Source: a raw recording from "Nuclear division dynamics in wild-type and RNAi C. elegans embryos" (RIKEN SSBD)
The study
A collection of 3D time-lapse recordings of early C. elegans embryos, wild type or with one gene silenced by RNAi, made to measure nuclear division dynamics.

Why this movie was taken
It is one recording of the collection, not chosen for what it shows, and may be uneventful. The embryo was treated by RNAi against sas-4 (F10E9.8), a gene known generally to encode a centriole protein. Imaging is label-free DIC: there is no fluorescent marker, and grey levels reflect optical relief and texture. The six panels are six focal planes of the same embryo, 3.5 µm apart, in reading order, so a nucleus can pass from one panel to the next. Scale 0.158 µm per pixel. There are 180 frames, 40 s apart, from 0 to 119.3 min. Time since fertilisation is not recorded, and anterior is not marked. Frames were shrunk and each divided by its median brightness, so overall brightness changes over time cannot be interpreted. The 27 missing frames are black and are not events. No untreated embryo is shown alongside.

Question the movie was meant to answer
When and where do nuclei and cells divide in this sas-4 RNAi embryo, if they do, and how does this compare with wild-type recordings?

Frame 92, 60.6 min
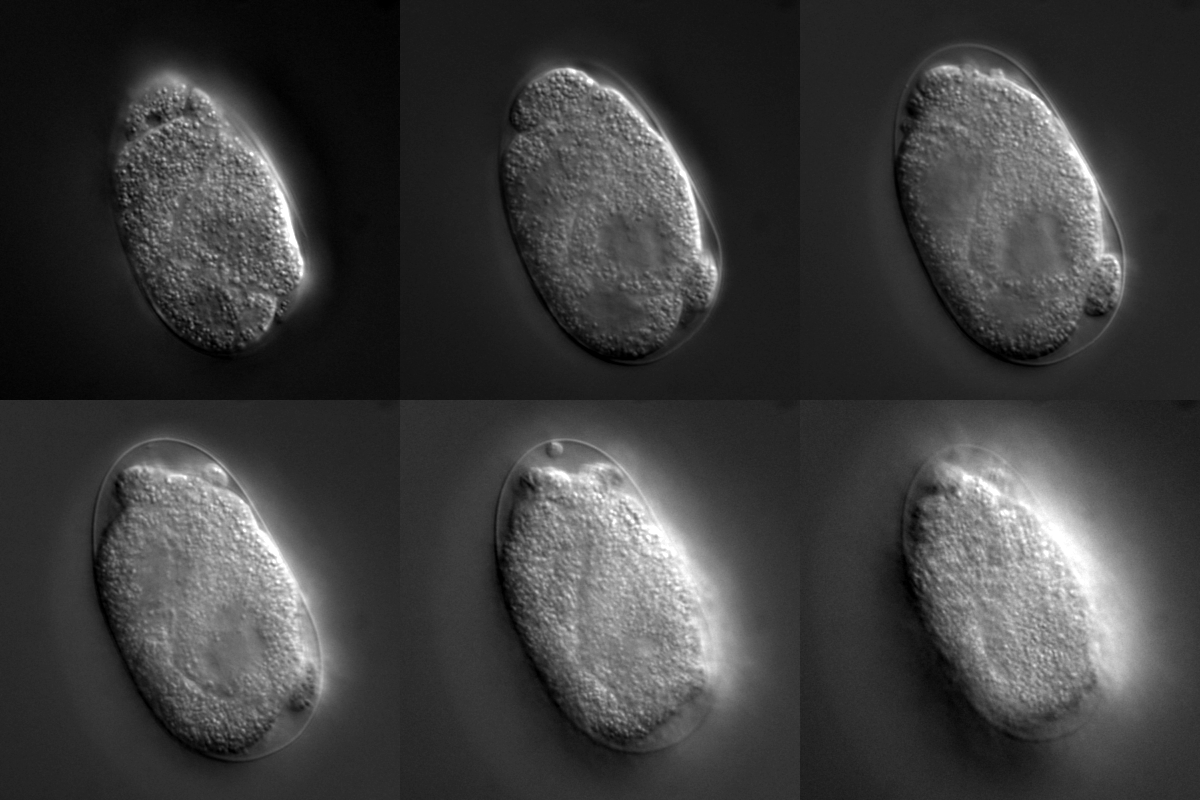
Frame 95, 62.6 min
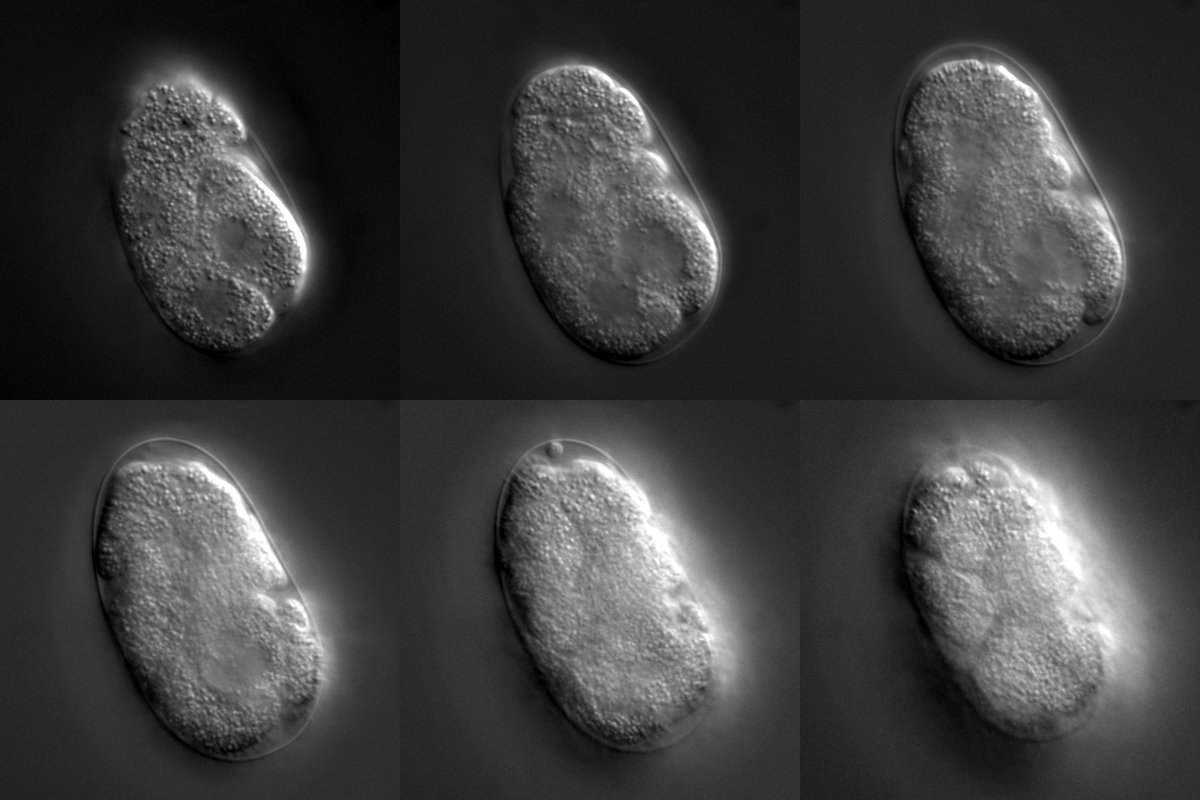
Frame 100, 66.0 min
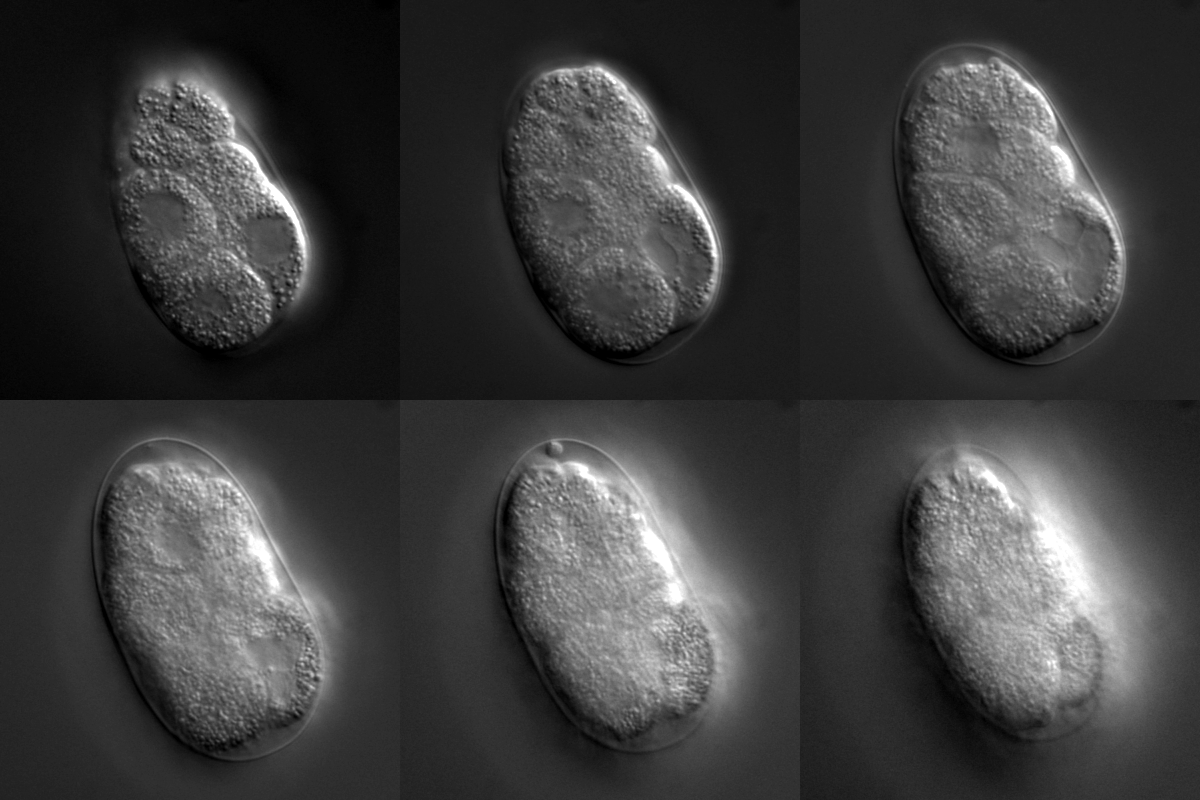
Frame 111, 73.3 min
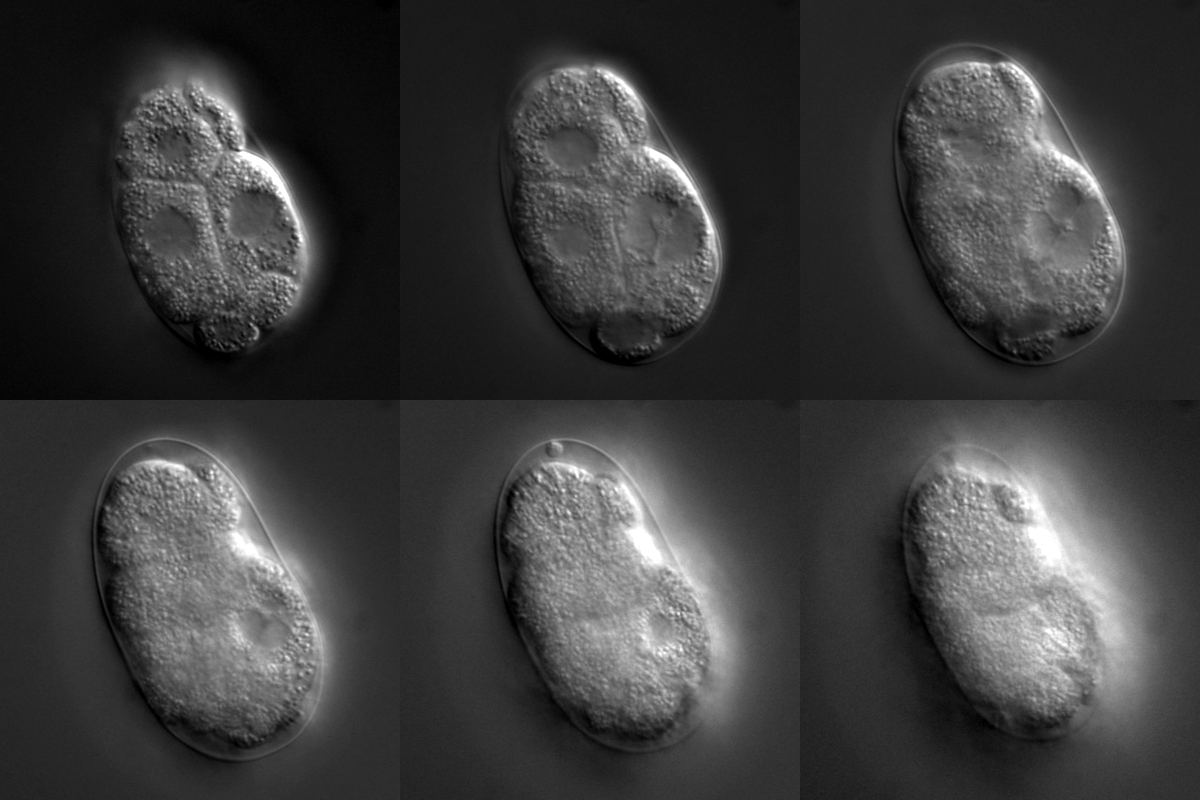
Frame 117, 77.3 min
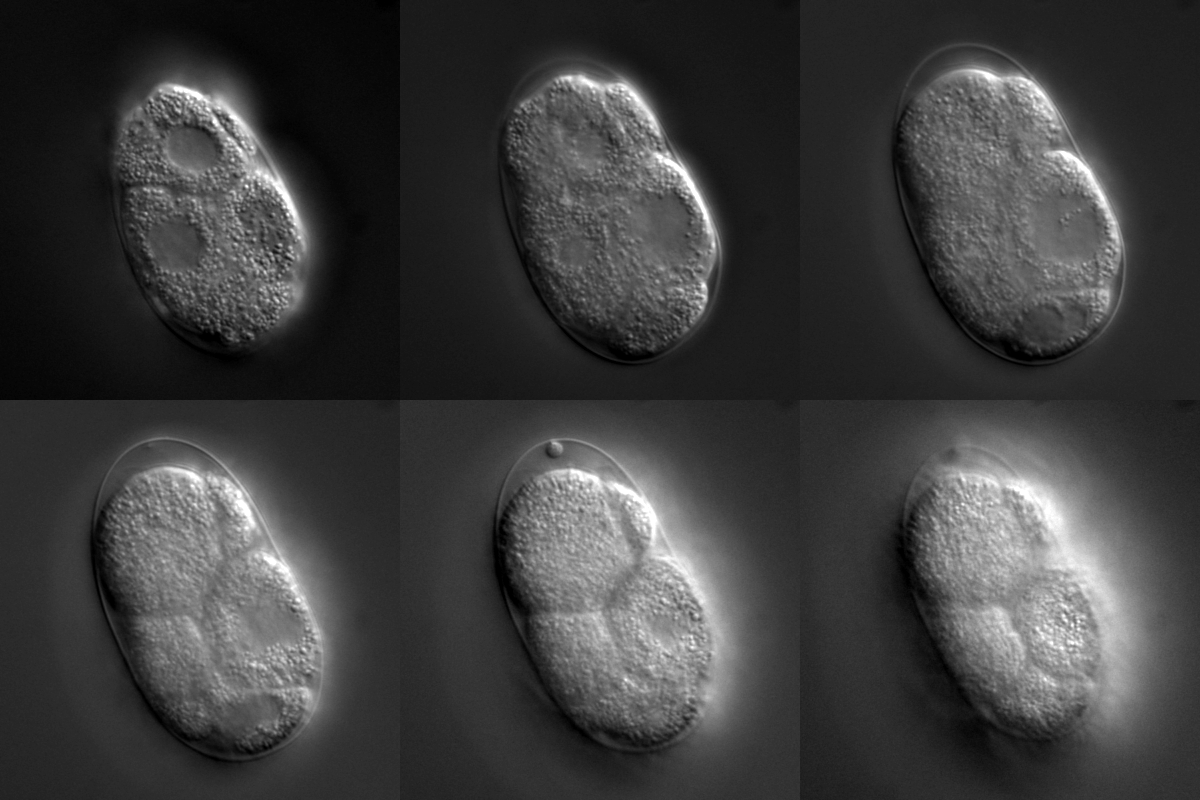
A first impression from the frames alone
A neighbour's nucleus appears to take over cytoplasm that AB cut off, giving a possible mixed-lineage cell. Frames: AB's cut from about 62 min does not reverse, unlike its two earlier cuts. By 73-77 min the former anterior AB cytoplasm surrounds a sharp nucleus that seems to come from the lateral P1-derived division, and AB's cross-section has fallen by more than half. Established knowledge: AB and P1 cytoplasm differ in fate determinants and are normally kept apart by membrane. Inference: an anucleate AB piece fused with, or was entered by, the neighbour, and having a nucleus with its own spindle and furrow may be why this cut was stabilised. The alternative is that AB supplied this nucleus, which would make it AB's first successful chromosome separation.

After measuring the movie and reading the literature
Cytoplasm cut off one cell may join its neighbour
In one worm embryo short of a centriole protein, the large front cell lost about half its measured volume at its third failed division while its neighbour's descendants gained nearly as much, and a nucleus followed from the neighbour came to lie in the enlarged front part, though no opening between the cells was seen.

First, what is missing. No membrane opening was seen, no AB-only tracer exists in this label-free movie, the volumes were not re-outlined blind, and wild-type volumes were not measured. The case is 1 of 3 AB cuts in 1 of 2 sas-4 embryos.

After sas-4 RNAi centrioles fail to duplicate (established knowledge). Here AB repeatedly cuts off cytoplasm without a nucleus. The first cut (f40-43) is reversed by f47-51, the second (f73-82) largely by f86. The third, from about f92, differs.

At that moment the neighbouring lateral cell, a P1 descendant, divides with two poles. One mitotic zone in p3 at f92 becomes two at f93-94. The anterior spot is recovered in 11 of 12 sampled later frames, ending as a sharp nucleus in the top cell at f117, while AB's own nuclear zone is about 20 um away and reforms as a large multi-lobed nucleus (seen). So the nucleus is the neighbour's.

That AB cytoplasm joined that cell is inferred from volume. From f90 to f115 AB fell from 11,034 to 5,528 um3, counting the anucleate strip, and the P1 lineage rose from 8,996 to 13,802 um3; the total changed by 3.5%. The three clearest planes alone give -45% and +53%. The P1 share was 0.42 at two cells, 0.45 at f90 and 0.715 at f115; shifting boundaries by 12 px does not close the gap.

Against this, the old edge can be followed in lower planes to about f112, moving as if AB were squeezed; an anucleate strip persists to about f122 and may then rejoin AB; and boundaries in p1-p2 at f90 and near P2 at f115 are weak.

Could processing make it? No projection or averaging across planes was used. But the frames were shrunk, planes are 3.5 um apart, the caps above and below are not imaged, blur enlarges outer outlines, and four frames in the event are missing. Volume leaving and entering the slab remains the main rival.

The second sas-4 movie is no clear repeat: an anucleate strip merges with the smaller cell between f62 and f64 and the larger cell's area falls 23% from f28, but half of that came before the merger and the strip's owner is unknown. One wild type showed nothing similar by eye.

The record does not mention this. The nearest paper opened, PMC3254656, shows AB-to-P1 flow after laser fusion. What would be new is transfer without a laser, after a failed AB division. Cause, and any stabilising role of the nucleus, are untested. This is a lead.

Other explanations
1. No transfer: AB retracts, is squeezed aside or leaves the slab, and the lateral daughter rounds up into its place. For: moving edge in p4-p5 to f112; strip persists. Against: the P1 lineage would need about 4,800 um3 from unimaged depth while a similar AB volume left it. About 0.3.

2. AB supplied the anterior nucleus. For: without the nuclear track volumes fit better (AB plus anterior cell +14%, remaining P1 lineage -25%). Against: paired spots inside the lateral cell at f93-94, 20 um from AB's nucleus. About 0.05.

3. Outline, focus or identity error. Against: total conserved, f25 and f90 agree, +/-12 px does not remove it. For: one analyst, drawn once, not blind; DIC blur in outer planes. About 0.1.

Within the main reading, damage or compression breaking a membrane independently of sas-4 cannot be excluded.

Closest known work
NEAREST OPENED: PMC3254656, passages. Laser-induced AB-P1 fusion in wild-type two-cell embryos gives cytoplasmic flow from AB into P1, attributed to higher AB pressure. Same: AB cytoplasm into the P1 lineage. Differs: made by laser between two nucleated cells. Left as new: apparent transfer without a laser, from a failed AB division, to a dividing neighbour's daughter.

PMC4238951, opened in passages: sas-1 mutants with monopolar, bipolar and tripolar spindles; passages read do not mention anucleate pieces or exchange.

PMC1175842, opened in passages: methods only.

Not opened, abstract opening only: PMC9016623, unilateral furrows in multinucleate Dictyostelium; PMC4723337, unregulated EFF-1 causes ectopic fusion in C. elegans; PMC10158834, sperm centriole inheritance.

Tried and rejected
Granularity kymographs in p5-p6 did not separate AB from P1 cytoplasm, so texture could not be a lineage tracer. Brightness and contrast kymographs followed the edge to about f112 but are affected by DIC shading and did not decide between squeezing and fusion. Registration on a top strip returned -15 to -22 px in x for f98-117 and about 0 at f92; the shell looks fixed in the panels, so this was judged a false match and not used. The flank strip as the whole cut-off piece fits poorly, at 783 um3. Frames 99 and 104 were displayed for outlining but not outlined. Ten searches were made; eight aimed at fusion, anucleate pieces or monopolar division found no such case, two were for the source and for sas-4.

